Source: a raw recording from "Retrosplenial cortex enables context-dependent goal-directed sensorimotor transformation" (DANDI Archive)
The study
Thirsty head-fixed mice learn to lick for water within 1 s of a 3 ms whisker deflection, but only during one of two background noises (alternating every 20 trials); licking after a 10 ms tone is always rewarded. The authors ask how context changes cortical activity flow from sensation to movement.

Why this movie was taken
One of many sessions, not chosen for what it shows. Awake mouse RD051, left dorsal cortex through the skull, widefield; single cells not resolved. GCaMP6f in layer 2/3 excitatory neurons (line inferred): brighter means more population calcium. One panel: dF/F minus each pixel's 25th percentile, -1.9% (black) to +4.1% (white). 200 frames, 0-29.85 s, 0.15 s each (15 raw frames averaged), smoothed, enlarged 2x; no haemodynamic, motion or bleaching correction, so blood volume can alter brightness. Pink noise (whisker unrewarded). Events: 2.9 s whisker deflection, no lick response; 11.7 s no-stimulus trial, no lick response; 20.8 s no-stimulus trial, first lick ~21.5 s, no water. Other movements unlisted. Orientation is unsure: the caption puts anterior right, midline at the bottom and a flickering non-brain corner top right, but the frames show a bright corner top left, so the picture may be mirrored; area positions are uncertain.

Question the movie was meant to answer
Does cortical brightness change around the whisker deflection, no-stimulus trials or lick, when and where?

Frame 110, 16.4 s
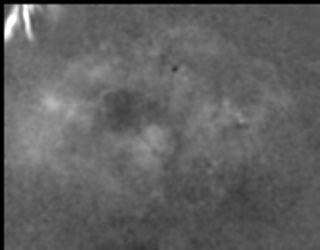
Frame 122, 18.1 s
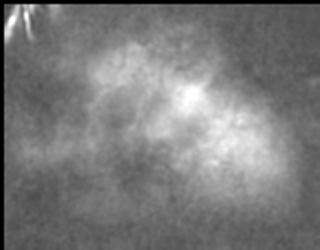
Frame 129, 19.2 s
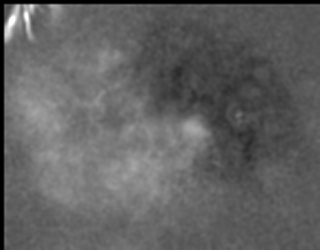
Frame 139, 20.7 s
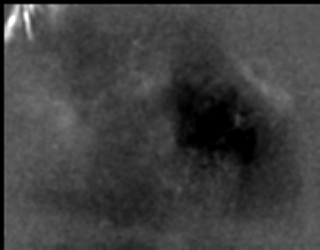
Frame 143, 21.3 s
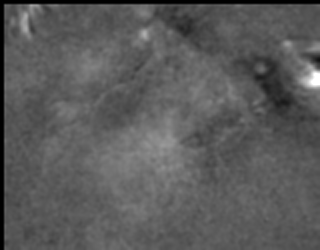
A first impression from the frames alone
The deep trough has an almost straight border that runs along a vessel seen earlier. Frames: at 20.4 s the side of the trough facing the central cortex is a sharp, nearly straight line, still visible at 20.7 s. In the close-ups it falls close to the elongated dark vessel branch at 8.9-9.3 s and the streak at 19.5 s. The 18.8 s burst also ends near this line. Inference: the edge could mark a vascular territory, which would favour blood for the trough, or a cortical area border that happens to lie under a vessel. Calcium signal pooled through scattering tissue and skull would not usually end so sharply. The border is also nearly parallel to the image axis, so a processing or display artefact must be excluded. The notes do not explain this edge.

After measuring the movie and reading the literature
Dark patch with one nearly straight edge
In one event in one mouse, a dark patch that followed a bright burst over the front of the brain had a nearly straight rear edge; blood absorbing light is the likely cause of the darkness, but why the edge is straight was not tested.

One event in one mouse carries this finding, and the tests that could settle its cause (a reflectance channel, a raw vessel or skull image, unsmoothed frames) could not be run.

After a bright burst over the oblique frontal territory (peak frame 124), brightness falls to a trough (minimum frame 136, 1.8 s later). The trough's posterior side is nearly straight in frames 134-141: in the 135-138 mean it lies at x=172-181 across 76 rows, with 2.1 px scatter and 1.7 degrees tilt. The step is about 1.7-1.8% dF/F, mostly 6-9 px wide. The listed start, frame 126, is the burst; the trough's border begins oblique and irregular at 132-133.

Could processing make it? There is no 16-pixel block rhythm and no equal step outside these rows. Fifteen-frame averaging, smoothing and enlargement blur edges rather than make them. Subtraction of each pixel's 25th percentile could imprint a fixed step, but the upper-band step is near zero once the trough ends (frames 143-147). Black clipping exaggerates the anterior dark area, but 0% of pixels near the upper edge are clipped in frame 137. Artefact is unlikely, not excluded.

The vessel claim holds for about half the length. The upper edge lies 2.9 px behind a streak of frames 130-131, but the vessel of 9 s bends 10-12 px away lower down and its shape does not match the edge (r=-0.45). Other vessels are dense enough for chance contact. The burst's border only roughly coincides, tilted 19.5 degrees.

Blood is the likely source of the darkness. Vessel-like streaks precede it, and the one GFP control has a similar oblique dark trough, although without the straight edge. In RD055, 1 of 5 other movies, a dark area is bordered by a vessel. Against a fixed vascular or bony limit, the same movie's dark event at frames 186-190 crosses the line, and the other session of RD051 has no such line. The lower step outlasts the trough in frames 143-147, so bright posterior calcium contributes to at least part of it. Overlap of blood in front and calcium behind remains a close rival.

Blood dimming of green fluorescence is known, best matched by PMC12119086 and PMC7647397. The source paper, in the passages read, does not report such an edge. What remains is a caution: in uncorrected single events, a sharp dark border need not be a cortical area border.

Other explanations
1. Overlap: blood trough in front meets still-bright posterior calcium, and the vessel lies near by chance: about 35%. For: posterior side is bright; lower step survives the trough in frames 143-147; vessels are dense. Against: 6-9 px width along 76 px is sharp for scattered calcium light (inference).
2. Neural suppression or a cortical area border: about 10%. For: territory covers the caption's orofacial/motor positions. Against: GFP trough, burst border of another angle. Untested without reflectance.
3. Skull suture or another fixed optical boundary: about 8%. For: straight, roughly mediolateral; many coherent steps of both signs at x=172-184. Against: absent in the same mouse's other session, and frames 186-190 cross it.
4. Codec, display, averaging or registration artefact: about 7%. For: x=175 is near 176=11x16, and the edge is parallel to the image axis. Against: no block rhythm, finite width, develops from an oblique border.
Vessel or vascular bed: the remaining 40%.

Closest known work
Nearest opened: PMC12119086 (passages): in GFP mice, blood occlusion gives signals comparable to activity signals, spatially heterogeneous, also in widefield. Same: blood can make calcium-like dips. Differs: no straight-edged trough in passages read. 
PMC7647397 (opened, passages): widefield signal spreads about 1 mm; vessels dim fluorescence, with changes >=10% dF/F cited near large vessels. Same mechanism; differs: no trough border. 
PMC11177117 (opened, passages): corrects darkening of green fluorescence as haemoglobin rises. Differs: acetylcholine data, no border. 
PMC7481125 (abstract only): retrograde dilation into pial arteries in awake mice. 
PMC8270975 (abstract only): order of vascular events along arbours.
Left as new: only the single example of a nearly straight limit.

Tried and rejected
16-px block test: none found. Step detector across 6 movies: finds RD055's vessel (x=185-189) but ranks x=176 21st in the main movie, so it does not single out this edge. RMS-step and covariance maps: no line common to all movies; main movie cov 74 at x=176, same-mouse session -33. Vesselness along shifted copies: not selective in frames 60-64. Row sigmoid fits: unstable widths, so slope half-width was used. Eight literature searches and a ninth gave no report of such an edge in titles/abstracts.

